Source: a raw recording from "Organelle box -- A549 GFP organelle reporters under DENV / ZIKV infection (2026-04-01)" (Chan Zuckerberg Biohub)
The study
Live A549 human lung adenocarcinoma cells, each well carrying one GFP-tagged organelle marker (SEC61B, TOMM20, EEA1 or CLTA), were imaged in 3D every 6 hours on a spinning-disk confocal, either uninfected or infected with Dengue or Zika virus, two wells per condition.

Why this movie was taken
It is one of 16 uninfected control fields with the EEA1 marker (wells C1 and C2; this one is C1), for comparison with 17 Dengue and 17 Zika fields. Nobody chose it for its content, and it may be uneventful. Left panel: GFP-EEA1, marking early endosomes, as a maximum projection that may not span the whole cell depth; it is reduced in size and shown with gamma 0.7, and the brightest parts can saturate. Right panel: label-free phase of the same field, one plane, reconstructed from brightfield. Scale 0.352 µm per pixel, each panel about 210 µm wide. Only 4 frames, at 0, 6, 12 and 18 h after the first; cells can move, divide or detach unseen between them. Contrast is fixed across this marker's movies; bleaching, drift and focus are uncorrected. No channel marks nuclei or infection.

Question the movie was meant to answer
Without virus, what do the EEA1 signal and the cells' shape, number and position look like over 18 h, and does anything change?

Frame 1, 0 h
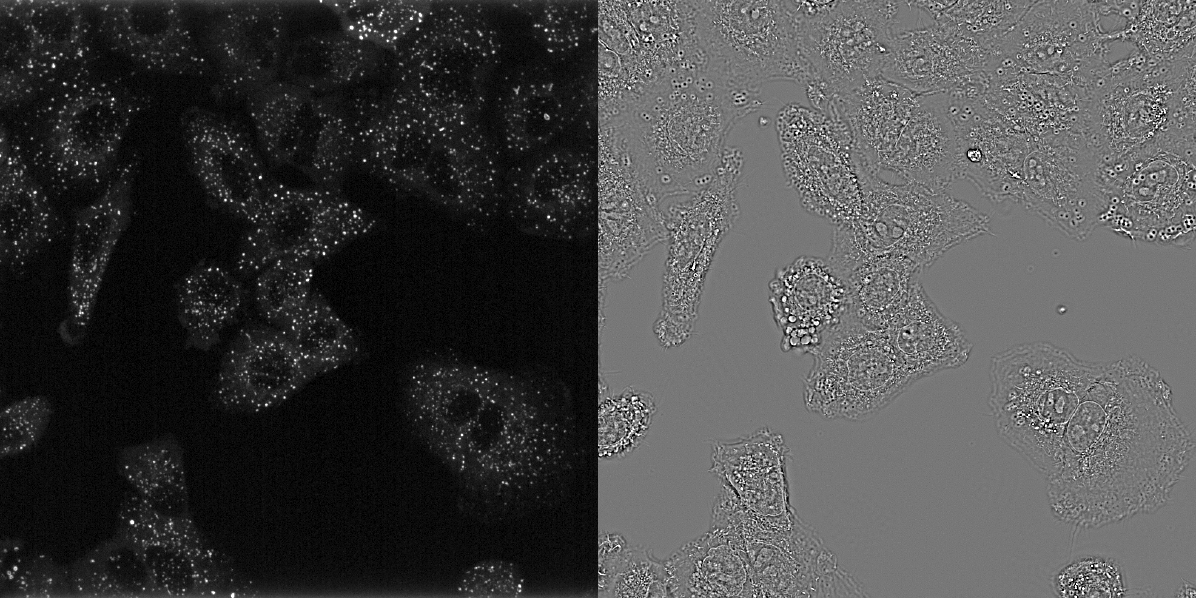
These A549 lung epithelial cells hold a dispersed population of early endosomes, the organelles marked by GFP-EEA1, where incoming cargo is normally sorted; no cargo is labelled here. EEA1 is a long coiled-coil tether that cycles between cytosol and membrane. It docks where active Rab5 and the lipid PI3P coincide, then helps incoming vesicles and endosomes capture one another and fuse; cargo is next recycled or sent on towards lysosomes. Dengue and Zika are known to enter by endocytosis, and tracked Dengue particles mostly pass through Rab5 endosomes before fusing in later ones (PMC2592694), so this uninfected field shows how endosomes and cells behave without virus.

Each cell holds many separate puncta around a darker nucleus and out towards its edges, over a faint haze that is probably unbound cytosolic EEA1. Puncta brightness and haze vary between cells, probably reflecting expression level and cell thickness. One cell cut by the top edge has about three times the usual haze and very bright puncta, so it probably expresses the most GFP-EEA1. In another cell near the right edge, EEA1 outlines a single ring 2-3 µm across, perhaps a swollen endosome or macropinosome.

The culture is subconfluent, with a crowded sheet beside small islands and open substrate. Most cells are spread. One pair of nuclei with clear nucleoli shares a broad, thin lamella, either two closely joined cells or one binucleate cell. An elongated cell reaches into the gap. A rounded cell with a blebbed margin beside the central island keeps distinct endosomes; it could be stressed, poorly attached or near division, and one frame cannot decide.

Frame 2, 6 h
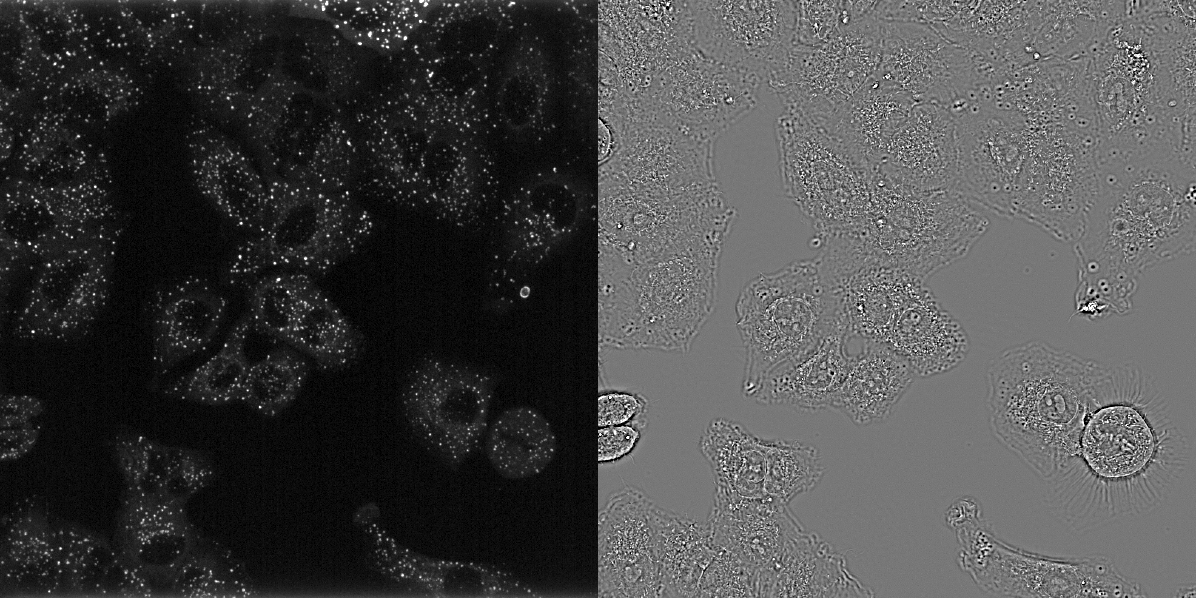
Without virus, the cells keep dividing, spreading and moving while their early endosomes stay dispersed. One member of the two-nucleus pair has rounded up beside its still-spread neighbour, so the pair was two cells rather than one binucleate cell. It is almost certainly in mitosis, probably near metaphase: phase shows no nucleus but strands aligned across the cell, and EEA1 is about a third dimmer along the same band, as expected where a chromosome plate excludes cytoplasm. Radiating retraction fibres anchor it where its lamella lay, as when focal adhesions disassemble at mitotic entry (PMC9106588). Its EEA1 puncta remain as dense as in spread cells, over an even haze, so early endosomes have not dispersed into cytosol. At the left edge, two compact cells pressed together lie where one compact cell was before, so they are probably new daughters. The central island's lower member is replaced by two smaller cells, again most simply by division.

The blebbed cell's place is now taken by a flattened cell, probably the same one recovered, which argues against it having died. The elongated cell is no longer recognisable; it may have spread into the advancing left sheet. Cover rises from about two-thirds of the field to nearly three-quarters. At the right, a cell has pushed a debris-carrying process about 25 µm beyond the sheet's earlier edge. In its ruffled tip EEA1 outlines a ring about 4 µm across, perhaps a macropinosome, since these form from ruffles and can recruit EEA1 through PI3P (PMC4179697); a swollen endosome or cell fragment is also possible.

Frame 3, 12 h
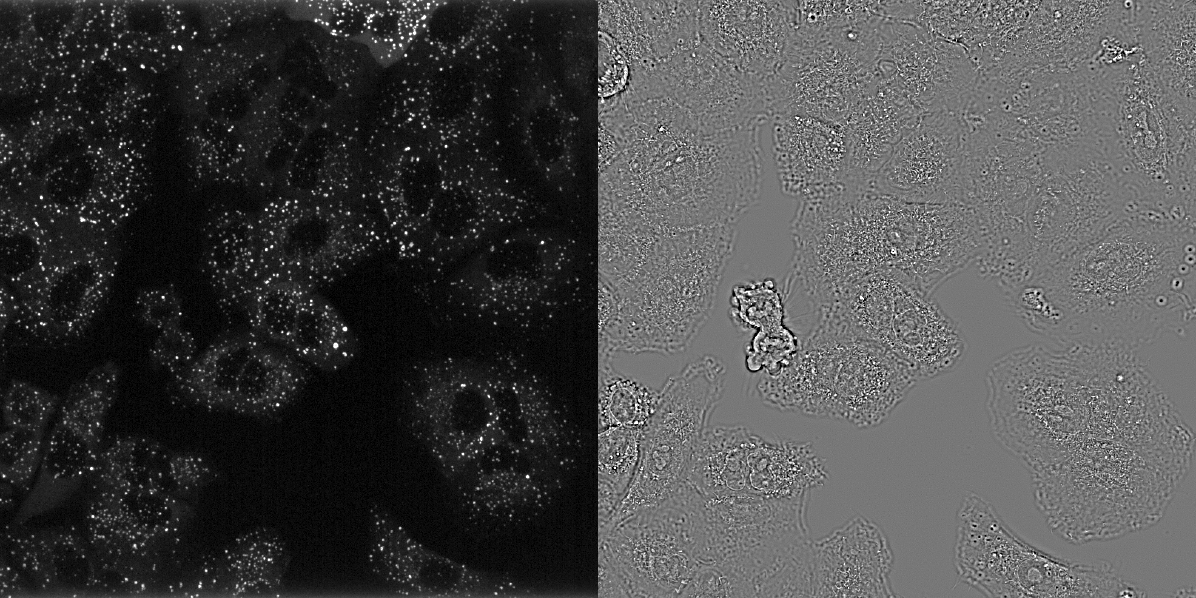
Division and respreading now reshape the right-hand island. The mitotic cell is gone, and the island has expanded into a broad, flat group with three dark nuclei: probably its spread neighbour and two daughters, although the division itself went unseen. Scattered EEA1 puncta surround each nucleus, as expected if endosomes are shared between daughters and keep working. The presumed daughters at the left edge are also flattening, with an elongated cell now beside them.

Beside the central island, the flattened cell has given way to two compact, heavily blebbed lobes joined at a waist. Both retain distinct puncta, so late cytokinesis, when cortical tension drives blebbing, is a good possibility; apoptosis is the main alternative, and respreading would rule it out. The island's two lower cells have closed the gap between them.

The culture spreads most in this interval, from nearly three-quarters to about 85% of the field. The left sheet has advanced along its upper margin, and the right part of the sheet has moved down towards the right-hand island, where a cell body now fills the substrate that its process had reached. The bright EEA1 territory at the top now contains two nuclei, so it is two cells or a binucleate one. The EEA1 ring is no longer seen. Elsewhere endosomes remain dispersed, with no consistent clustering or loss, and typical punctum brightness is nearly unchanged.

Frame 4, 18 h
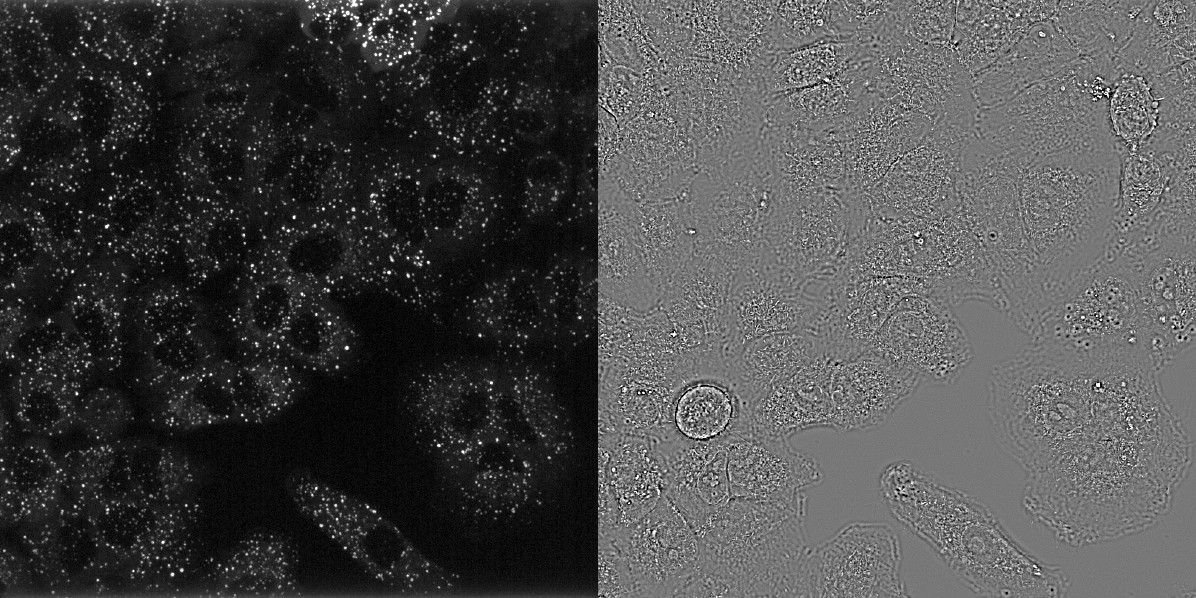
By 18 h the blebbed pair beside the central island has respread as neighbouring cells, seen as two dark nuclei each surrounded by EEA1 puncta. This supports late cytokinesis at 12 h over apoptosis, although identity across six unseen hours is inferred. Those cells and the advancing left sheet have closed the gap to the island, so division, spreading and migration together bring cover to about 90% of the field.

At the upper right, where one elongated cell lay, two compact cells now sit end to end, joined by a narrow neck, each with its own smaller EEA1-free nucleus. They are probably fresh daughters still attached, though a neighbour moving in is possible. Another cell, where the left and lower sheets meet, is now a smooth sphere about 20 µm across, probably in mitosis. It still holds many EEA1 puncta, nearly as dense as in its neighbours but dimmer; its height could put some outside the imaged depth, and overlap with neighbours could add others, so this need not mean EEA1 has left its endosomes. The elongated cell that entered from the lower edge has moved further into open substrate, while the right-hand island is largely unchanged.

Near the right edge, cells contain round vacuole- or droplet-like bodies without EEA1 enrichment. The two bright nuclei at the top now have a phase boundary between them, so they belong to neighbouring cells that share high EEA1 signal, perhaps sisters. Elsewhere puncta stay dispersed. They are slightly denser per covered area than at 0 h, but other uninfected fields show the same rise as they fill in, so it probably follows crowding.

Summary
These uninfected A549 cells kept a dispersed population of early endosomes while the culture divided, spread and filled in. EEA1 docks on membranes carrying Rab5 and PI3P and helps early endosomes fuse. In nearly every cell and frame it marked many separate puncta around a dark nucleus, over faint haze.

At 0 h a crowded sheet and small islands bordered open substrate, with about two-thirds of the field covered; by 18 h cover was about 90%, the largest step falling between 6 and 12 h. At 6 h one cell of the right-hand pair was round on retraction fibres, with an EEA1-poor band that fits a chromosome plate. By 12 h that group was flat with three nuclei, as expected after division and respreading. A flattened cell beside the central island at 6 h was replaced by two blebbed lobes at 12 h, then apparently by two spread neighbours at 18 h, which fits late cytokinesis. Between 0 and 6 h single cells at the left edge and in the central island were each replaced by two, and at 18 h two compact cells joined by a neck lay at the upper right. The left sheet closed its gap by 18 h, when another cell had rounded up, and the right part of the sheet advanced between 6 and 12 h. An elongated cell at the lower edge moved into free substrate between 12 and 18 h.

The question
This movie partly answers the question. Without virus, EEA1 remains punctate and dispersed in all four frames, with no field-wide clustering, swelling or loss. Typical punctum brightness and cytosolic haze hardly change; puncta per covered area rise by roughly 15%, and two other uninfected fields also rise as they fill in. Cells change more than endosomes do: they round (6 and 18 h), apparently divide in every interval, spread and cover more substrate. Single EEA1 rings, 2-3 µm across at 0 h and about 4 µm at 6 h, also occur. No death is clear. So rounding, blebbing and an occasional large EEA1 ring in infected fields need not mean infection.

Exact cell number and division rate are unresolved, because cells cross the edges and six-hour gaps hide events. Small changes in punctum brightness or number cannot be separated from focus, bleaching and incomplete depth. This is one field.

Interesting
1. Early endosomes appear to stay EEA1-positive through mitosis. The round cells at 6 and 18 h, and a dividing pair in another uninfected field, keep about as many puncta per area as spread cells, though those at 18 h are dimmer. Elsewhere Rab5 endosomes cluster at spindle poles as mitosis begins and move along spindle microtubules at metaphase (PMC6163544); no clear polar cluster is seen here, so timing or depth may hide it. Confidence is moderate for persistence and low for the dimming. Full-depth imaging every few minutes with a DNA dye and a PI3P probe would test this.

2. The bright territory at the top carries crowded, very bright puncta over haze three to four times the usual. It contains two nuclei by 12 h and a cell boundary by 18 h, so perhaps sisters inherited high expression. Excess EEA1 can cluster and enlarge endosomes in COS7 cells (PMC3673817). Here about half or more of the puncta saturate and none resolves as a clear ring, so enlargement is not established. Unsaturated imaging across expression levels, beside endogenously tagged cells, would decide.

3. Round, vacuole- or droplet-like bodies fill some cells in the upper field at 0 and 6 h and near the right edge at 18 h, without EEA1 enrichment. They could be lipid droplets, late endosomes or older macropinosomes, reflecting nutrition or stress. Confidence in their identity is low. BODIPY, LAMP1 and dextran labelling would distinguish these.

